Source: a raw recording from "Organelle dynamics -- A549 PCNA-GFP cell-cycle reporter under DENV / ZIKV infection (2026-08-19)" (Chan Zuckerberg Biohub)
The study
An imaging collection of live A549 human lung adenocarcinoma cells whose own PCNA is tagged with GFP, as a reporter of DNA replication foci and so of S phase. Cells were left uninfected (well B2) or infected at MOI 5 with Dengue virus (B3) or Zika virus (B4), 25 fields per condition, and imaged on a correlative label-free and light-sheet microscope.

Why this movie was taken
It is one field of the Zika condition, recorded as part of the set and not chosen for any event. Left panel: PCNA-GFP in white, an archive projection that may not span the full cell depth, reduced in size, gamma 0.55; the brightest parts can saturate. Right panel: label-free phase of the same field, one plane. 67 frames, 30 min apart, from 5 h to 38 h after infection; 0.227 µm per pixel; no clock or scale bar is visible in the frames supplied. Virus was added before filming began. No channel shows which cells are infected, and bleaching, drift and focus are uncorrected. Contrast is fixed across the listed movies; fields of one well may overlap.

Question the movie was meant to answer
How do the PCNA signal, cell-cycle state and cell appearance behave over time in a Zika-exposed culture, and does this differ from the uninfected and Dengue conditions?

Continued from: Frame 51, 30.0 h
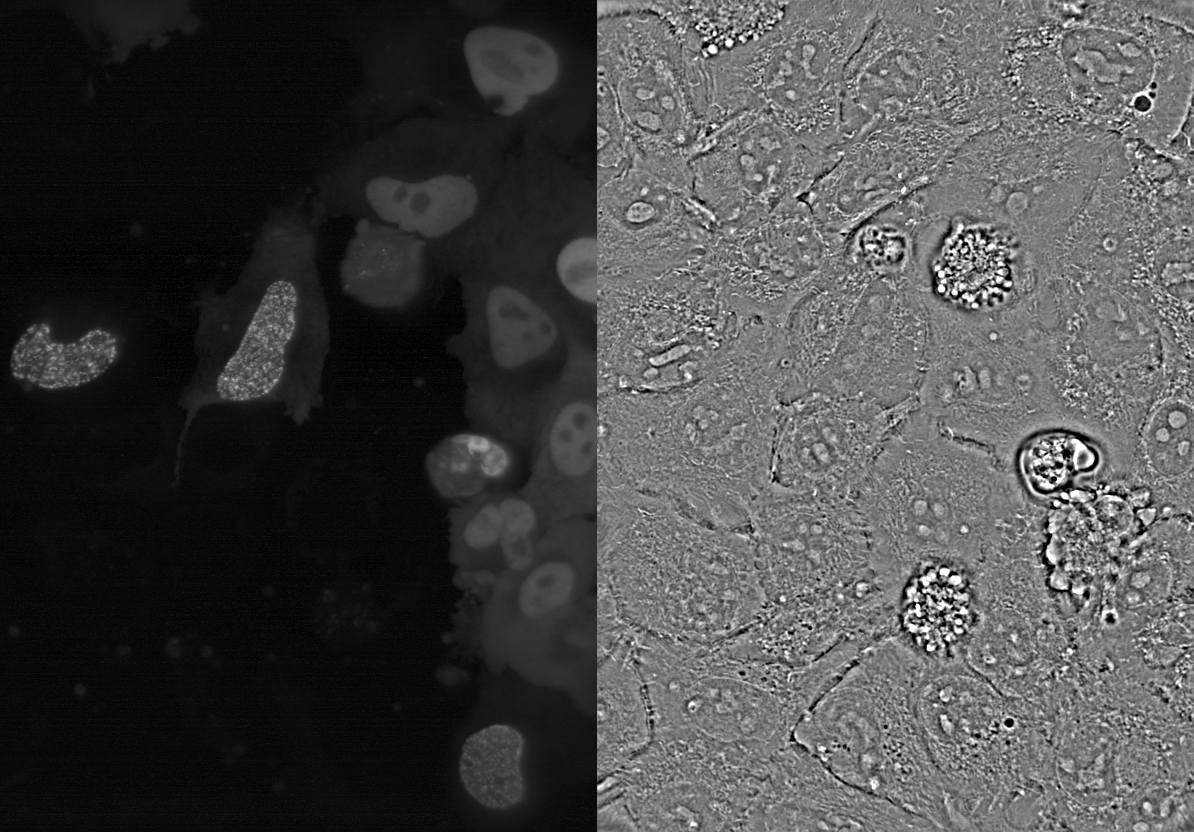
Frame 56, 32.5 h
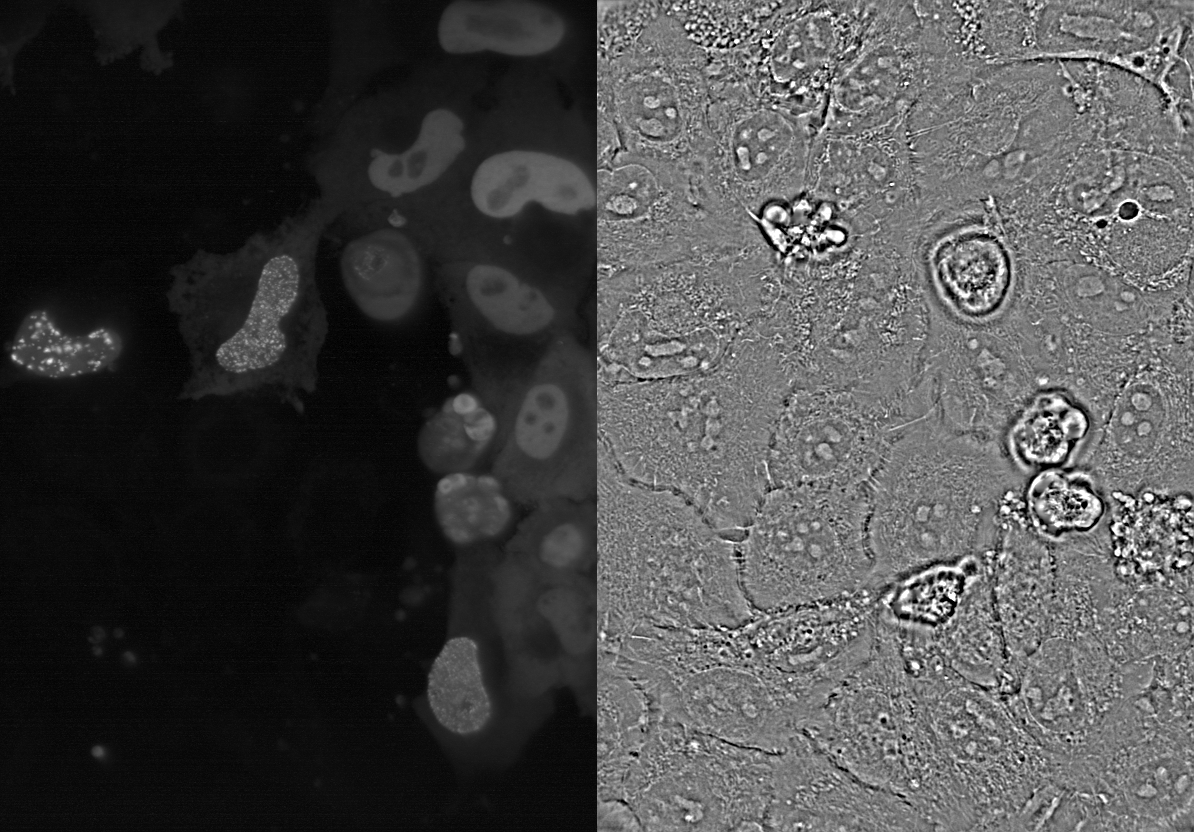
The dying cells have moved past blebbing into collapse. The labelled sphere left by the indented nucleus drew in its blebs by 31 h, leaving a shrunken, spotted PCNA-rich nucleus. By 32.5 h it has swollen with a smooth margin and that nuclear signal has faded, with no daughters, supporting apoptosis-like death and probably the start of secondary membrane failure. The lower of the two cells with misshapen nuclei followed its sister, becoming a blebbing ball by 30.5 h and forming bright PCNA caps by 31.5 h, so both daughters of the binucleate cell have died. To its right, a smooth-nucleus cell, a daughter of the neighbouring 13.5 h division, blebs at 32.5 h.

Death is not universal. Right beside the shrivelled unlabelled corpse, a neighbour rounded on retraction fibres with a chromosome plate at 31.5 h, cleaved by 32 h and was flattening by 32.5 h. The leftmost sister has consolidated its PCNA into a few coarse late-S clusters after roughly 13 hours, while the other keeps finer foci. A lower-right nucleus also replicates. This split could reflect uneven infection or differing sensitivity, neither measured here.

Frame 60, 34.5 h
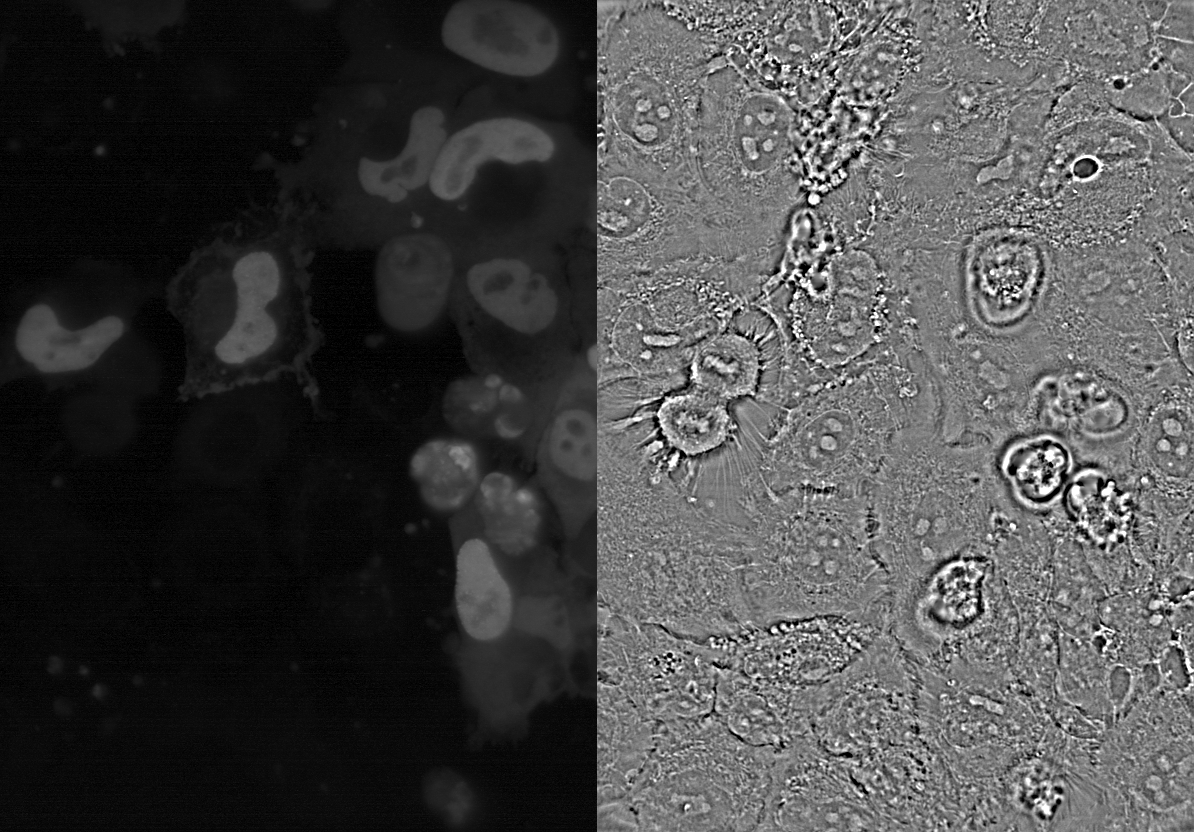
Both mid-left sisters have finished or stopped DNA synthesis, but by different routes. The leftmost nucleus drops from coarse late-S clusters to a few spots at 33 h and smooth PCNA by 33.5 h, the usual end of S. Its sister still holds dense, finer foci at 33 h, yet is almost smooth 30 minutes later; it never formed the coarse clusters. The lower-right nucleus fades from fine foci between 32.5 and 33.5 h in a similar way. Their edges stay sharp, so defocus is unlikely. They may have passed through late S between frames, but loss without a visible coarse stage could also mean aborted replication. The sisters' S phases lasted about 13 to 13.5 hours.

Death progresses alongside this. The blebbing cell beside the binucleate cell's dead daughters has rounded up with bright PCNA caps by 34 h, while the upper corpse loses phase contrast and PCNA signal, probably as its membrane leaks. A labelled cell at the lower right gains round PCNA-free hollows in its cytoplasm by 33 to 34 h, probably vacuoles. Unlabelled cells still divide: a lower cell is rounded at 33.5 h and no longer there as a sphere by 34 h, and a cleaved pair stands on retraction fibres at 34.5 h.

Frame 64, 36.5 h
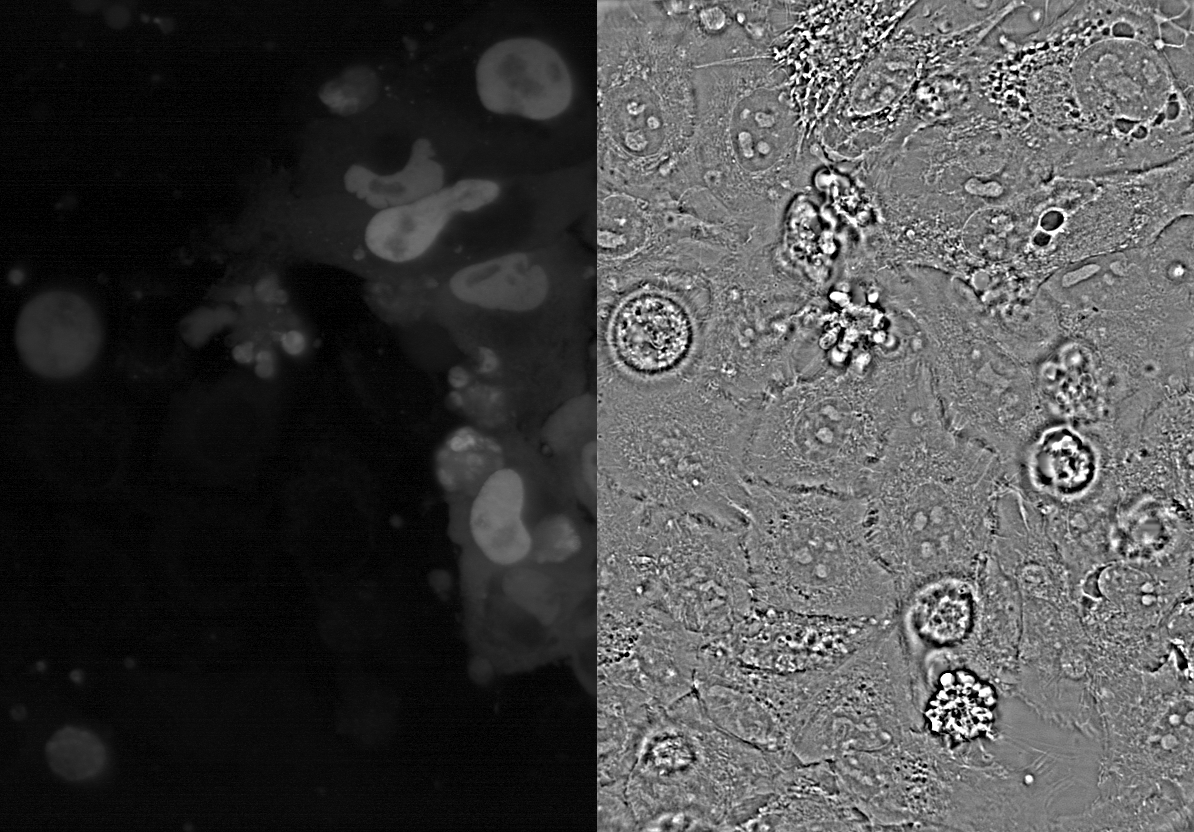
The two mid-left sisters, born together near 11 h, now reach opposite fates. The leftmost keeps a smooth nucleus until 35 h; by 35.5 h PCNA fills its contracting cell, and by 36 h the cell is a smooth sphere. This fits nuclear envelope breakdown about two hours after its foci disappeared. It has not cleaved by 36.5 h, so a mitotic delay is possible.

The other sister keeps an intact nucleus through 36 h, although its margin is already beaded and granular, then within 30 minutes collapses into PCNA-containing blebs. Loss from a flat cell, without mitotic rounding, suggests apoptosis from interphase. It makes aborted replication more plausible for this cell, without proving it.

The swollen dying sphere has lost nearly all its PCNA, consistent with membrane leakage, and another unlabelled cell blebs near the bottom from 35 h. The upper-right cell gains rounded perinuclear bodies, perhaps vacuoles; Zika causes extensive ER-derived vacuoles in other infected cells (PMC6971992), but infection is unverified here. Unlabelled divisions continue: the cleaved pair has respread.

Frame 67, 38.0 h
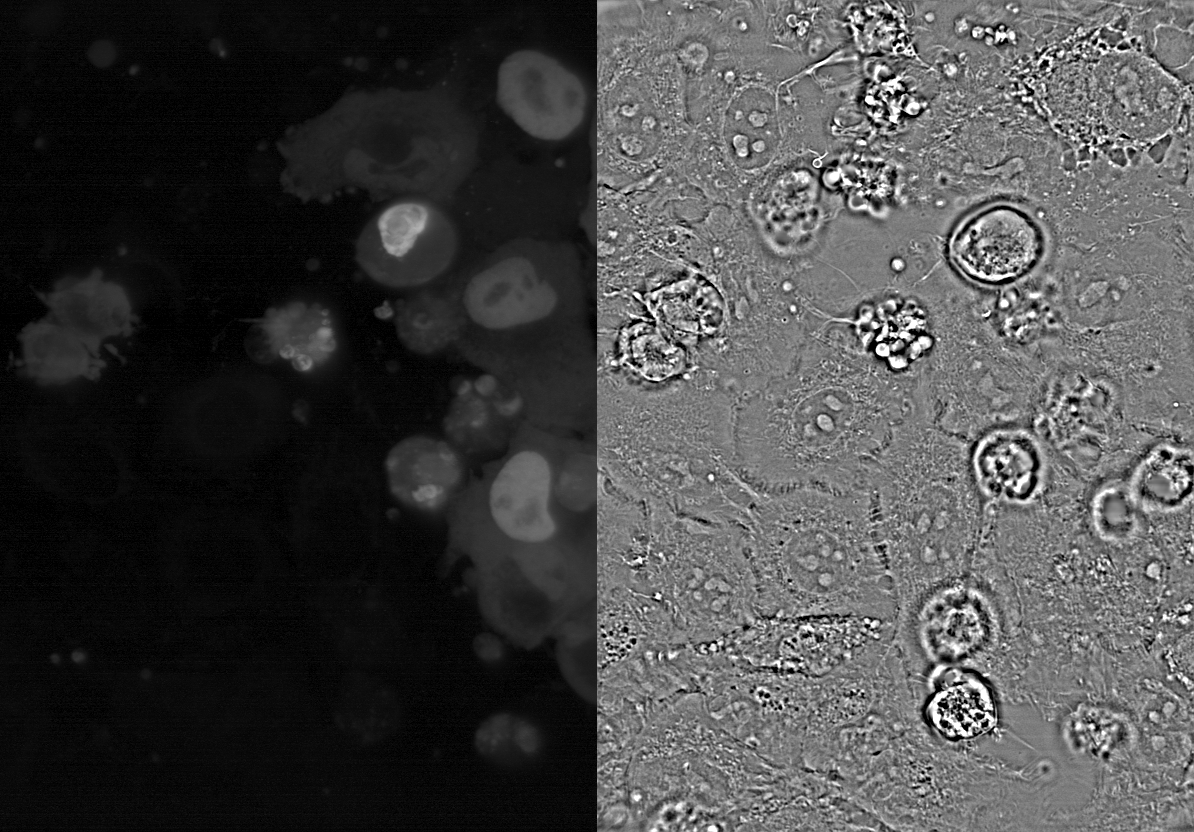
The mid-left sisters' split is now complete: one divides while the other dies. The leftmost cell stays a PCNA-filled sphere through 37.5 h, then by 38 h is two blebbing daughters. Its mitosis lasted about two hours, longer than the roughly one-hour divisions early on, so it was slowed but not blocked. Its sister remains a cluster of blebs, confirming death.

Death is still spreading. The elongated smooth nucleus, intact at 37 h, is shrunken, wrinkled and much brighter by 37.5 h as its cell blebs. By 38 h the blebs are drawn into a smooth sphere whose condensed nucleus stays bright, and whose cytoplasm still holds PCNA. That fits apoptosis-like condensation before the membrane leaks, since earlier spheres lost their PCNA only later. A right-edge cell also blebs at 37 h, and two granular unlabelled cells at the top collapse.

Above the sphere, a crescent nucleus bulges at 37.5 h, then its PCNA largely equalises with the cytoplasm while the cell stays flat, suggesting nuclear envelope rupture or early mitosis. Linking any one of these deaths to Zika needs an infection marker.

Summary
PCNA clamps gather at active replication sites during S phase and are unloaded as those sites close, so PCNA foci report host DNA synthesis, not Zika RNA synthesis. At 5 h about seven labelled nuclear bodies, one of them two nuclei, held foci. Several coarsened to late-S clusters, then turned smooth within about an hour (upper-left by 8 h, mid-left by 9 h, oval by 17.5 h). Other smooth nuclei entered S at 8, 12 and 13 h. Labelled and unlabelled cells divided, and two sisters born near 11 h started replicating at 19.5 and 20.5 h.

A labelled cell blebbed at 19.5 h, and the two daughters of a binucleate cell, both with misshapen nuclei, deteriorated from about 24 h and died at 27 and 30 h. Death became widespread from 29.5 h: cells retracted, blebbed and rounded, some with condensed PCNA-rich nuclei, then lost PCNA signal, probably through leaking membranes. The sisters' foci vanished by 33.5 h; one then divided slowly while the other died. By 38 h many corpses lie among flat survivors, and no intact labelled nucleus shows foci.

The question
This movie and its sister fields answer the question partly. S-phase entry, completion and mitosis continue in a Zika-exposed culture, with unlabelled divisions still seen at 34.5 h and a labelled one at 38 h. Cell appearance shifts from mostly flat at 5 h to widespread blebbing and rounding at 30–38 h.

That shift is absent from three uninfected fields filmed on the same schedule. High-contrast, rounded or blebbed material covered 0.9% or less of every field at 5–9.5 h. By 35–38 h it covered about 8% here, 5.5% in a second Zika field and 8% in one Dengue field, against 0.1–0.6% in the uninfected fields. Bodies persisting over two hours rose to about 7–9 per frame with virus and stayed at 0–2 without it. The rise began near 20–24 h in the Dengue field, 25–29 h in the second Zika field and 30 h here. Late death is therefore associated with virus exposure, and light damage alone is unlikely.

Replication differs less clearly. At 30–34.5 h about 35% of labelled nuclei here held foci, 18% in the second Zika field and 9% in the Dengue field; the uninfected fields ranged from 22% to 70%. One Dengue field cannot show whether the two viruses differ, fields of one well are not independent, and infection is unmarked in each cell.

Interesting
1. Two nuclei lost their foci without the coarse late-S stage: the indented nucleus at 22.5–23 h and one mid-left sister at 33–33.5 h. Both cells later died. Thirteen automatically tracked S-phase exits in uninfected fields all passed through stronger clustering, as did the other sister, which divided by 38 h. Aborted replication fits; faster passage through late S between frames is the rival. Two cells cannot settle it. Test: EdU pulses, γH2AX and Zika envelope staining across many sister pairs.

2. The indented nucleus regained foci for about two hours (25.5–27.5 h) and its cell died by 30 h. Its nucleoli show it is the same nucleus, and no mitosis intervened. Stalled and resumed replication, re-replication or repair could produce this; the event is clear, the cause is not. No other tracked exit reloaded foci, though most tracks were short. Test: faster imaging with EdU, RPA and cleaved caspase-3.

3. Two nuclei, probably in one cell, finished S about two hours apart (9 and 11 h) and entered mitosis together at 12.5 h. The cell cleaved into two daughters, both with fragmented or lobed nuclei, and both died. Replication timing may be partly nucleus-specific, while mitotic entry is shared. Missegregation from two nuclei, rather than Zika alone, could explain these two deaths. Test: membrane and histone markers, including in uninfected cells.

